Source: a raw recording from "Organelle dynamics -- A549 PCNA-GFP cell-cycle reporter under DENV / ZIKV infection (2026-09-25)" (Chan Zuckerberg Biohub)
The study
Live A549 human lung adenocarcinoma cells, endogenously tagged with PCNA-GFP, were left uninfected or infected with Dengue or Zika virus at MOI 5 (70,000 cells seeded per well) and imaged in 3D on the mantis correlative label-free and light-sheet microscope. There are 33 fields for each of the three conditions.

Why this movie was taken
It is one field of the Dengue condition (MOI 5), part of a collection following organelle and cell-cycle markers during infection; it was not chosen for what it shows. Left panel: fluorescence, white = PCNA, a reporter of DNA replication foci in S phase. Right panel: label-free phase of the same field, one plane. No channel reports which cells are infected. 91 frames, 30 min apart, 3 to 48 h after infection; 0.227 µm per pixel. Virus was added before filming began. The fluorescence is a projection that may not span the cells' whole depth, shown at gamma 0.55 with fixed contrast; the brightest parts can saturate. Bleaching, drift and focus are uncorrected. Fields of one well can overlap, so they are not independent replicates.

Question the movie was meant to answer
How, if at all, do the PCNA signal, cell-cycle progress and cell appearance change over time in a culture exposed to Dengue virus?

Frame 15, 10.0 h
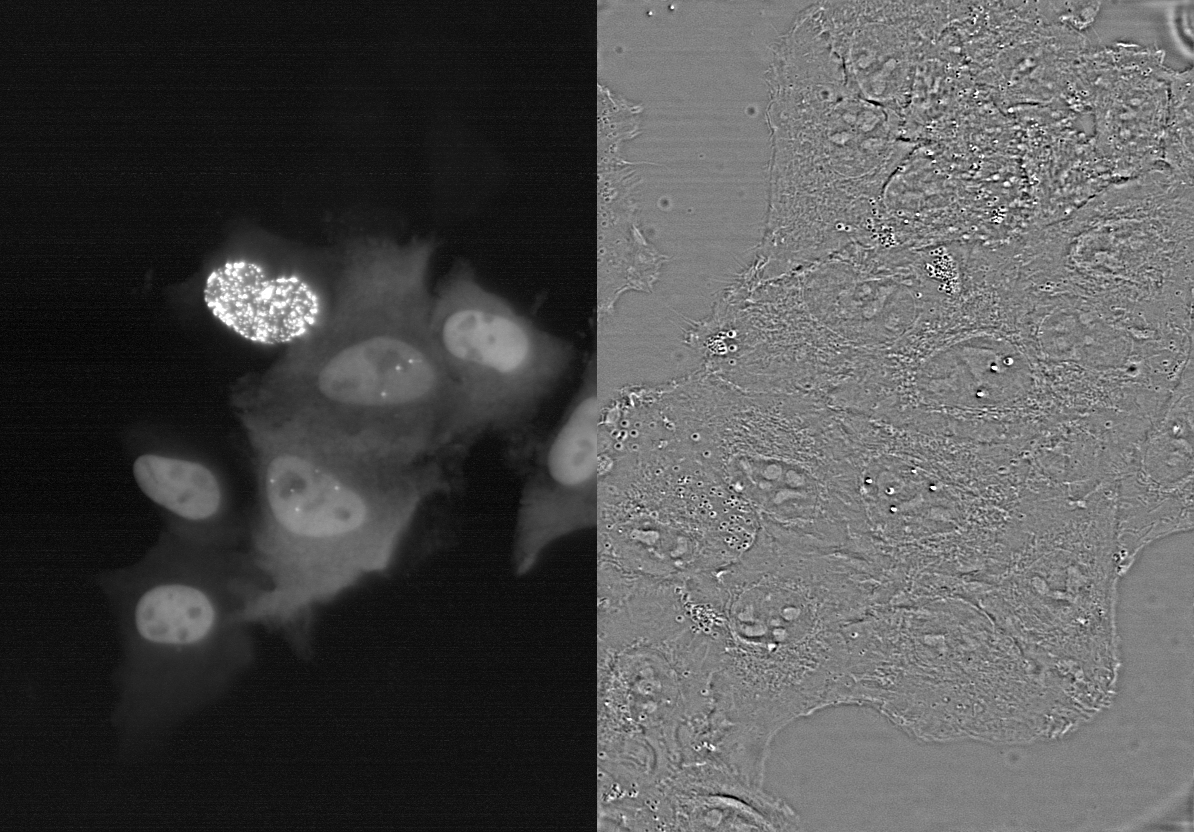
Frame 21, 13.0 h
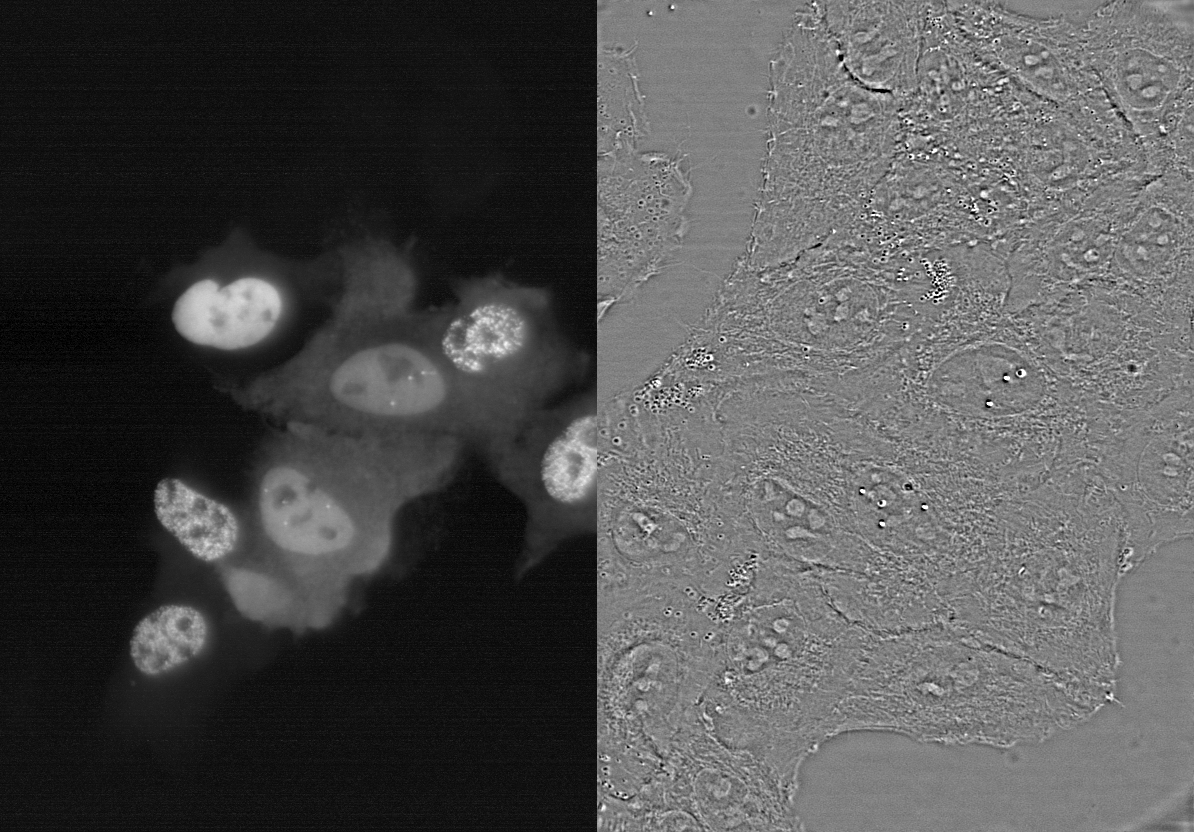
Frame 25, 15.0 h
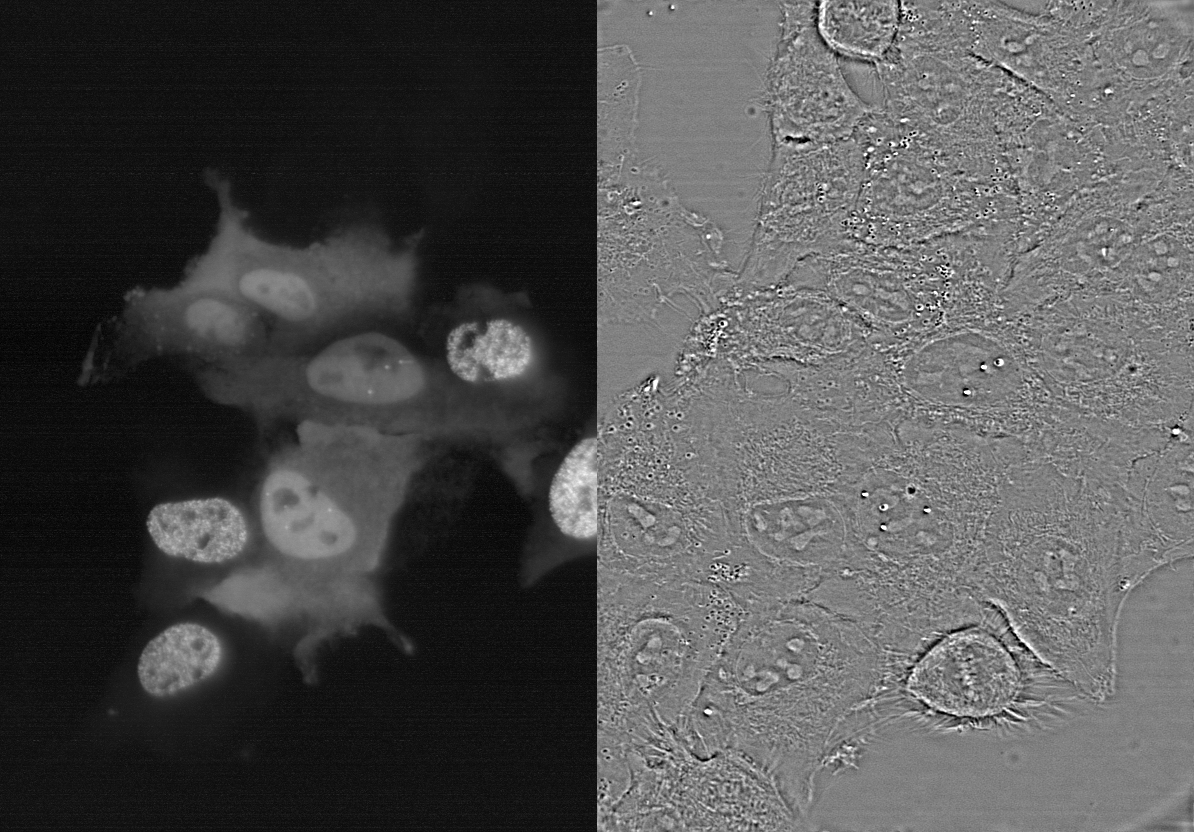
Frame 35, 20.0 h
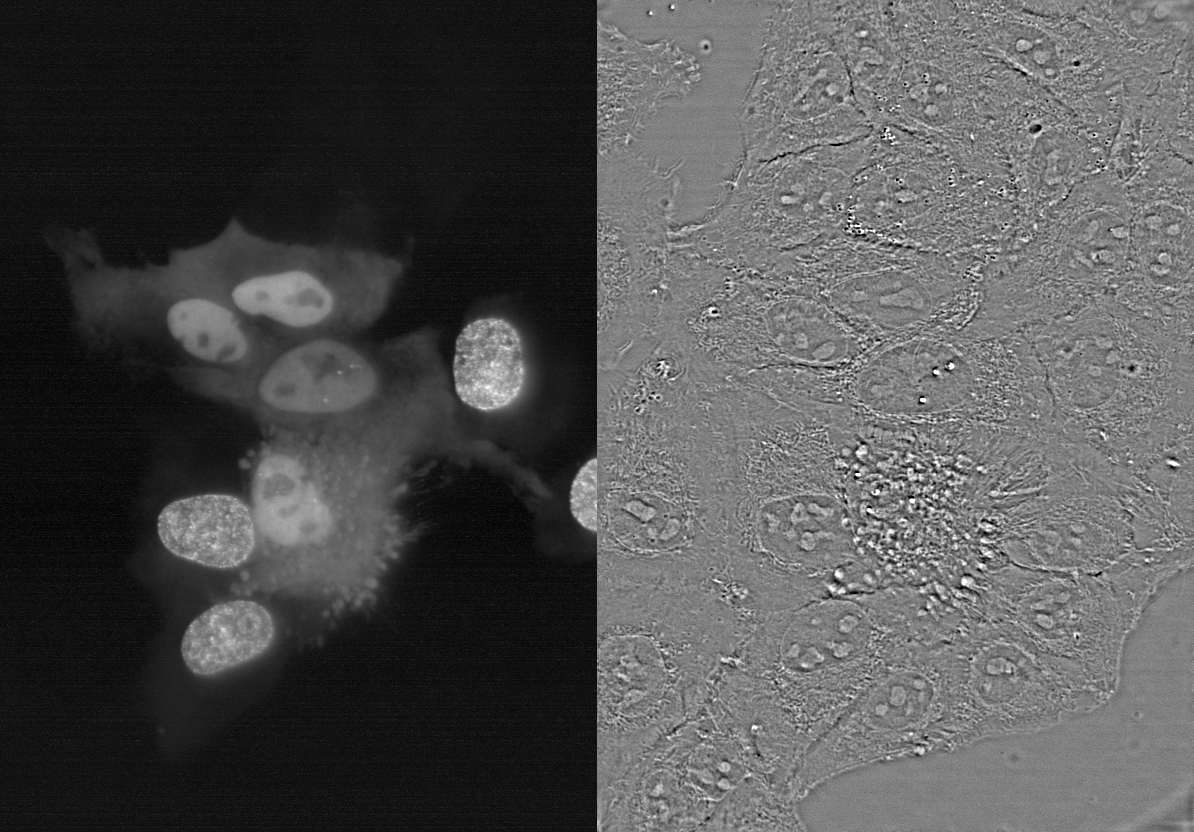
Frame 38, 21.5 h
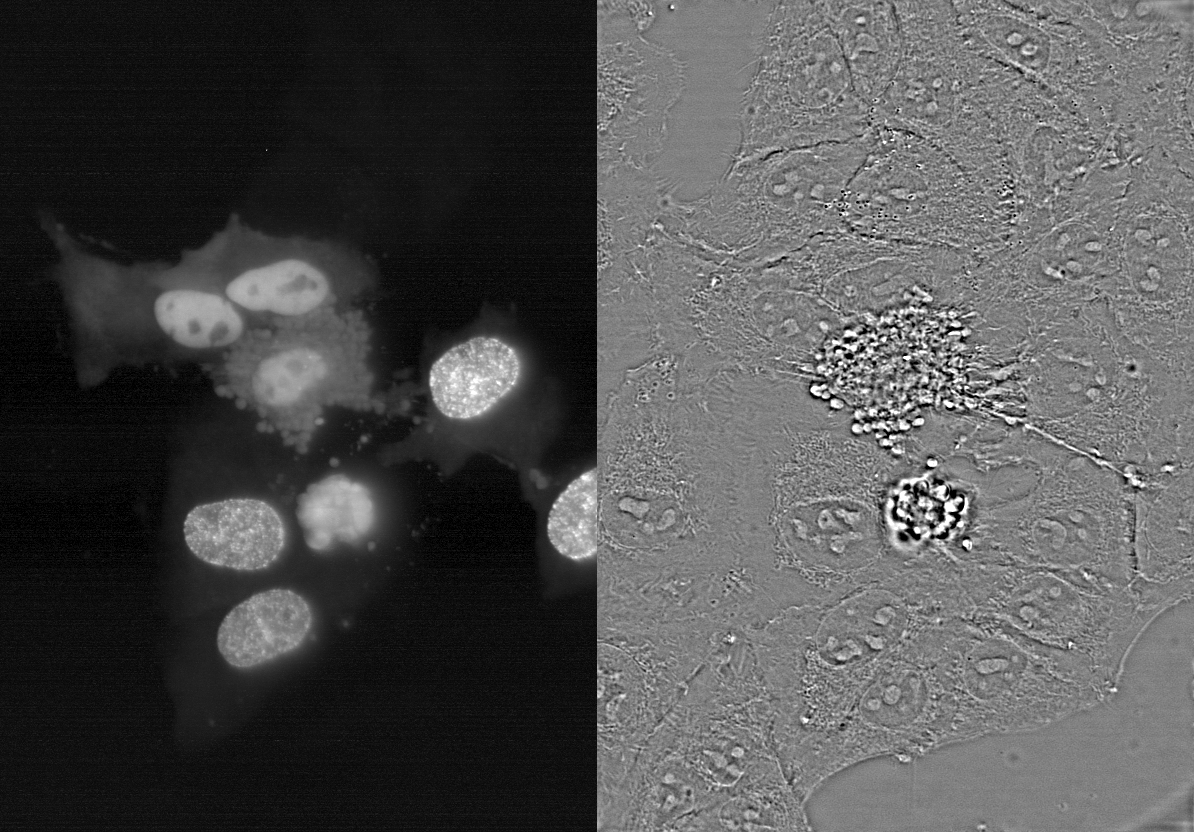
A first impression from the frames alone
Daughters leave S phase without showing the coarse late-S PCNA pattern seen in the earlier generation. Seen: the two nuclei replicating at 3 h pass through a high-contrast stage of large PCNA foci over dark nucleoplasm (3.0-3.5 h in one, about 9.5-11 h in the other) before turning diffuse. The four daughters keep finer foci over a growing diffuse pool and turn diffuse between about 22.5 and 24 h. In the sheets none reaches a comparable coarse stage, although the upper-right nucleus brightens and coarsens somewhat. Established: large late foci usually mark late-replicating heterochromatin. Inference: the daughters may have unloaded PCNA before finishing late replication (aborted S phase, dNTP limitation or checkpoint signalling). That would explain why none then divides, and the later hold would not be a simple G2 with complete DNA. A larger soluble PCNA pool, bleaching or saturation could also hide the coarse stage.

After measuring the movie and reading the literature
Dengue-exposed cells skip visible late-stage DNA copying pattern
In one dengue-exposed field, all four daughter cells (two sister pairs) lost the DNA-copying marker about a day after virus was added without the coarse late-copying pattern seen in 17 of 17 uninfected cells; whether their DNA was left uncopied, and whether the virus caused it, was not tested.

What cannot be tested comes first: these movies have no infection marker, EdU, DNA content or raw stacks. Nothing here proves that DNA was left uncopied or that the virus did it.

As a cell copies its genome, PCNA gathers in fine foci and finally in bright, coarse ones marking late replication; then it turns diffuse. The first reader thought four daughters in this Dengue field missed the last stage. They did: 4 of 4 stay at contrast 0.050-0.063 and turn diffuse at 23.0-23.5 h, whereas 17 of 17 uninfected exits peak at 0.084-0.129. They are two sister pairs, so two lineages. Across three Dengue movies, 5 of 11 exits after 22 h skip the stage, 3 are weak and 3 are coarse; outside the main field only 1 of 7 is a clear skip.

Could the projection have made it? A projection missing part of the nucleus could hide some foci, and without stacks that is not fully excluded. But the same projection shows the stage in 17 of 17 controls, foci stay resolved in the daughters, and saturation biases against the difference. Added diffuse light could dilute contrast, so each nucleus was compared with itself in absolute units: daughters rise 1.16-1.51-fold from mid to late S, 12 of 12 measurable controls 1.72-3.14-fold. No averaging was involved, and frames were consecutive.

Several measurements cut the other way. Foci width does not differ. One daughter is intermediate. S lasted 10.5-12.5 h against 13.5-15.5 h in 8 controls, yet one Dengue nucleus with an 11 h S did coarsen and others took 15-21 h. The daughters' nuclei reach normal final area. Two early Dengue nuclei that visibly coarsen fall slightly below the control range.

Curtailed replication remains the best reading. Two Dengue nuclei regained foci after turning diffuse, one after about two hours in C_3_0269, one after about 21 h in the main field; the other three daughters did not. Repair or re-replication is possible.

The claim that skipping explains failure to divide is not supported. Two C_3_0218 sisters coarsened fully and still did not divide while followed. By eye, 13 of 13 followed control exits reached mitosis within about 5.5 h; 5 of 6 early Dengue exits and only 1 of 11 late ones did, some late cells dying.

The nearest paper opened, PMC3447815, shows the same loss of late foci under hydroxyurea, with long S and eventual division. New is its appearance in a dengue-exposed culture without either. A stress-response mechanism is plausible from two opened papers but untested. No report was found in nine of ten allowed searches. EdU and DNA content at 22-26 h with viral-antigen staining would decide.

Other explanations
1. DNA completed, but late replication spread out or dim, as in low hydroxyurea where mid/late foci vanish yet cells finish. For: same look; normal final nuclear area; no return of foci in 3 of 4. Against: hydroxyurea lengthens S, here S is not longer; foci return in two Dengue nuclei. About 25%.
2. Cell-to-cell or lineage variation, not virus. For: four daughters are two sister pairs in one field; only 1 of 7 late exits elsewhere is a clear skip. Against: 0 of 17 control exits. About 12%.
3. Local stress from neighbours lysing at f35-38, just before the exits. For: timing. Untested in other fields; a possible trigger that overlaps with the main explanation.
4. Projection, display, saturation, focus or bleaching. Against: see projection note in the report. About 6%.
5. A global event at about 23 h. Against: control nuclei and the C_3_0218 pair coarsen at f37-46. About 2%.

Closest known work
Nearest: PMC3447815 (opened). Same: live endogenous PCNA imaging in which mid/late foci are lost, attributed to blocked late origins. Differs: HeLa, hydroxyurea, S doubled, cells complete S and divide. Left as new: the same loss in a dengue-exposed culture, without a longer S and without division.

PMC7366693 (opened). Same: stress response slows forks and cuts EdU within 1 h; discusses PKR. Differs: no infection or PCNA live imaging in the passages read.

PMC10653888 (opened). Same: A549, DENV4/ZIKV, p-eIF2a peak at 24 h, DENV4 translation arrest. Differs: no DNA-replication result in the passages read.

Not opened (search openings only): PMC9937006 (coronavirus polymerase, S arrest), PMC9469085 (parasite S arrest with PCNA sub-phases), PMC5464964 (PCNA cell-cycle reporter), PMC9640912 (live DENV ER reporter).

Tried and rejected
- 'Finer foci': rejected, autocorrelation width is the same.
- 'S shortened by the missing stage': weakened; S was 11 h in a nucleus that coarsened and 15-21 h in late C_3_0218 nuclei.
- Late Dengue against late control Mann-Whitney, p about 0.01: not relied on. Exits are sisters in shared wells, and C_3_0218 track 9 was scored low (0.043, and 0.36) only because its true coarse stage (0.121-0.124 at f36-38) preceded a 5 h tail of residual foci.
- Uniform soluble pool: a pool of 34-105% of the mean could lower control contrast to 0.063, but not the absolute late/mid ratio.
- 'Skipping causes non-division': not supported, C_3_0218 pair.
- High whole-window p95/p10 (2.96) of the upper-right daughter came from an earlier uneven phase.
- Zika not opened, so virus specificity is untested.

